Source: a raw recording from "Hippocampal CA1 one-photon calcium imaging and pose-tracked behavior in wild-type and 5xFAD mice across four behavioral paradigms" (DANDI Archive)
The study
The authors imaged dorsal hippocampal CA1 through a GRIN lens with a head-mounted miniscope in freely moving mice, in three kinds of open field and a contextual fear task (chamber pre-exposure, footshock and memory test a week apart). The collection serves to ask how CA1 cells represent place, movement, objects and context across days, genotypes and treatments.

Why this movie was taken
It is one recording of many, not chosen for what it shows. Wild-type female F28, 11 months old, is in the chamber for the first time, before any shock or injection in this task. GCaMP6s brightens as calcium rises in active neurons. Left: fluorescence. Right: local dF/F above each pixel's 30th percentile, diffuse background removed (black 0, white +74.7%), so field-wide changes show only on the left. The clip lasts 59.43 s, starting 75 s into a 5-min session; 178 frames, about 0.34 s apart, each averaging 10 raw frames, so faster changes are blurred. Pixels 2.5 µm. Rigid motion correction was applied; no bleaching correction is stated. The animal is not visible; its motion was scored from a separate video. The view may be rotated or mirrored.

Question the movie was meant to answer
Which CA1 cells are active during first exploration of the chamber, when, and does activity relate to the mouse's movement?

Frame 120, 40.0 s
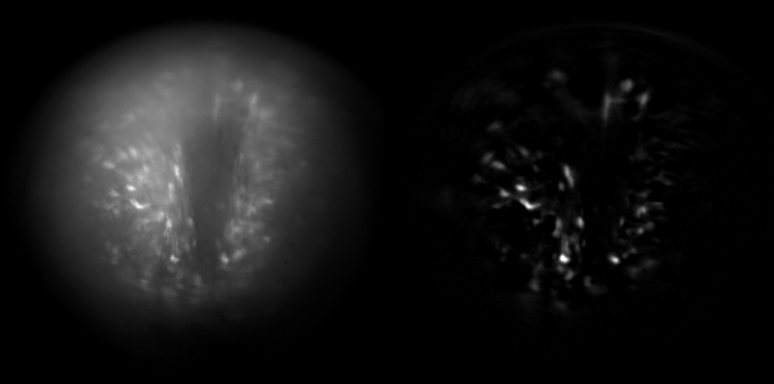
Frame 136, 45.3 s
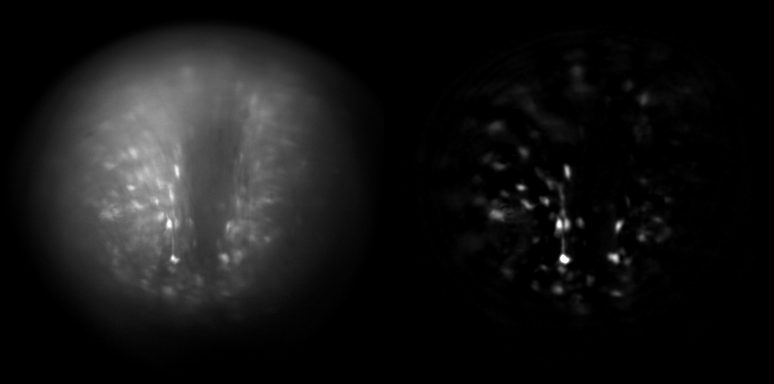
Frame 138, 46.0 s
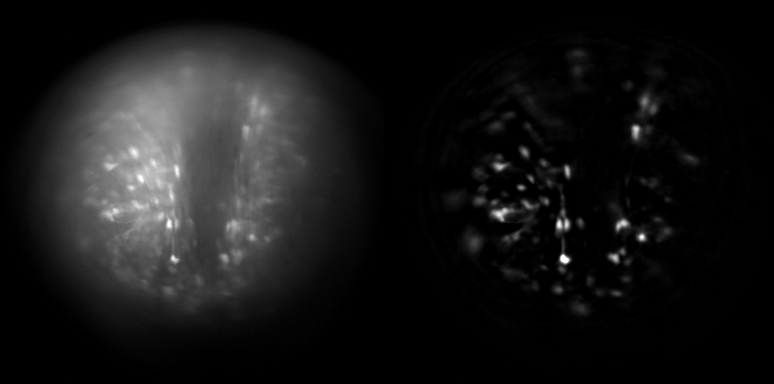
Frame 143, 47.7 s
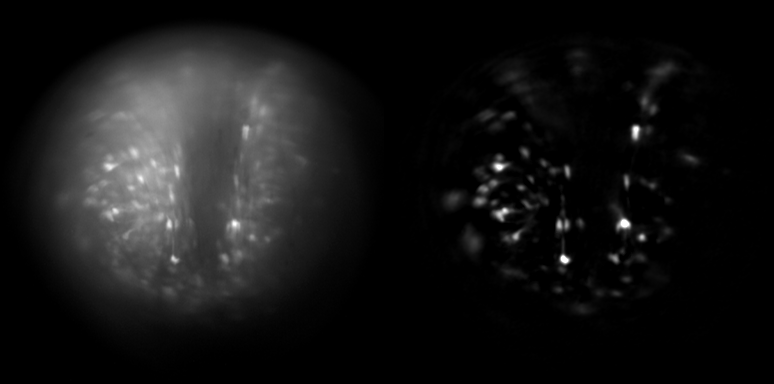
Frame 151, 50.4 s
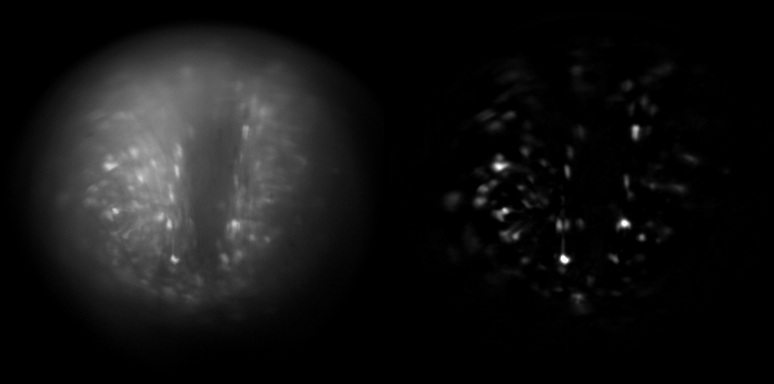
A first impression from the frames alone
A neuron with little visible activity for 35 s switches on with a strong soma-and-dendrite event, then fires again repeatedly. Seen: the low soma is inconspicuous until 35.6 s, then reaches the display ceiling by about 37 s with a bright straight process and plume while most of the field is near its quietest. It rises again at about 44 s and 51 s, and stays bright to the end. The three main peaks are roughly 7 s apart, but three events cannot establish a rhythm. Established: in other work, a dendritic plateau in CA1 can create a place field abruptly in a new environment. Inference: a large first event followed by repeated firing is the pattern expected of such a cell, here on a first visit to the chamber. Returning to one preferred place or behaviour, or an interneuron with state-dependent firing, would look similar.

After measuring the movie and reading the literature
A quiet memory-area neuron starts firing strongly
During a mouse's first visit to a chamber, one hippocampal neuron shows no clear activity for the first 35 seconds of the clip and then has three strong calcium events; it is 1 of 52 strong cells to do so, which is no more than chance timing allows, and nothing here shows that it learned a place.

The tests that would decide the proposed meaning could not be run: the mouse's position, the 75 s before the clip and the remaining session were unavailable. What follows concerns one cell in one minute.

The observation holds. In the raw fluorescence panel a cell body at (174, 259), with a straight process above it, shows no transient for 104 frames. It then climbs from about 9 to 90 grey levels over about 2 s from 34.9 s, and rises again near 43.6 and 50.7 s. Soma and process appear together as sharp structures, close neighbours follow other time courses and drift is small, so this is a neuron and not focus or bleed-through. Averaging ten raw frames hides spike timing and any fast lead of dendrite over soma, but cannot create the silence or the three events. The level climbs because calcium has not decayed; the first rise is the largest, by an uncertain factor, since soma pixels clip at the later two. The one-minute excerpt could by itself have made an ordinary sparse cell look newly switched on.

Is it a plateau-driven onset? A first event with extra dendritic signal would have supported it. One measure suggested that. Against unsaturated soma pixels the process rises by about 0.8 of the soma in all three events with one flank, and 0.68, 0.98, 0.69 with the other. The first-event plume coincides with other cells and with strong movement, and cannot be assigned.

Is the pattern special? Three of 242 components are strictly silent until 30 s and then have at least three events; random timing gives 5.7 to 9.3, and eight are active only early. Across five other movies the counts are 1 of 120, 2 of 254, 12 of 272, 1 of 119 and 0 of 59, none clearly above chance. Against my reading, this is the only such cell among the 52 strong ones, though 8 of 52 start late; it is the brightest component; and its first event is its largest rise. My earlier figure of 15 of 52 was too loose. In the memory test two components lie equally near its registered place, so identity is unresolved.

The literature weakens the inference further. Late tuning on first exposure is common in miniscope data (PMC8775446). New fields arise with and without plateau-like first transients, and large transients often form none (PMC12483510). Complex spikes are not required in novel mazes (PMC5526666).

I conclude: ordinary selective firing of a probable pyramidal cell (about 70%), with plateau-driven onset not excluded (about 15%). Silence in the clip, three events and the shared soma-process signal are seen; cell type, place and mechanism are untested.

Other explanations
1) Plateau-driven field formation (BTSP): about 15%. For: novel chamber, silence within the clip, largest rise first, about 2 s long, a plume at event 1 only. Against or missing: no position; no proof of silence before the clip; no dendritic excess once compared with unsaturated soma pixels, left flank; no population excess of late starters. In 22-mouse two-photon data large transients often form no field, and complex spikes are not required in novel mazes. 
2) Movement or state as the specific driver: included in the ordinary account. Event 1 begins at 34.9 s, just before and into the highest motion bin (858), but events 2 and 3 fall on 472 and 358, near the mean 378, and motion of 539-657 at 0-6 s gave no response. 1 of 3 events fits. 
3) Interneuron: about 10%. Against: a single straight process and discrete events on a flat baseline; not excluded by morphology at this resolution. 
4) Artefact for soma and process: under 3%. Both are sharp in the raw left panel, neighbours differ in time course, drift is small. For the plume alone, mixing with other cells is likely. 
5) A 7 s rhythm: not testable with three events (intervals about 7.1-7.9 s).

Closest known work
Nearest: PMC8775446 (opened), CA1 miniscope in freely moving mice on a novel circular track: 25% of place fields present at first arrival, mean tuning latency 247 s. Same: cells becoming selectively active late on first exposure. Differs: position known, many cells, younger mice. 
PMC12483510 (opened): two-photon, head-fixed; new fields form with BTSP-like and non-BTSP-like calcium dynamics, including in novel environments, and large solitary transients often make no field. Same: sudden onset with large first transient. Differs: lap-resolved position; shows first-event size alone cannot identify mechanism. 
PMC5526666 (opened): intracellular recording in novel mazes; place-related input often grows suddenly and complex spikes are not required. Differs: electrophysiology, virtual reality. 
PMC13247236 (abstract only): plateau-like calcium events form odour responses in CA1. 
What is left as new: only the single example showing soma and attached process together in a one-photon view; no new phenomenon.

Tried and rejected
Process leading soma at event 1: half-rise 0.3 s before the soma core, but 35.72 s against 35.69 s for the unsaturated soma ring; no lead at 0.34 s sampling. 
Larger dendritic share in event 1: seen in a first measure, gone against unsaturated soma pixels over the same frames; the two measures use different soma references, so this is not final. 
Plume as this cell's dendrites: not separable from co-active neighbours. 
My own earlier count that 15 of 52 strong components first fire after 30 s was too loose, because it ignored small early events; the strict count is 8 of 52, and even that detector misses some small early events. 
First event largest as a population signature: 21 of 43 late-starting components here against 17.8 expected; 33 of 62 against 24.5 in rec_16239856, but fewer than expected in three others. Not consistent. 
Co-onset with the population: 12, 7 and 8 components start near the three events, 12 expected. 
Cross-session identity: sessions register (r 0.46 globally; 0.51 locally), but two candidates are equally near.

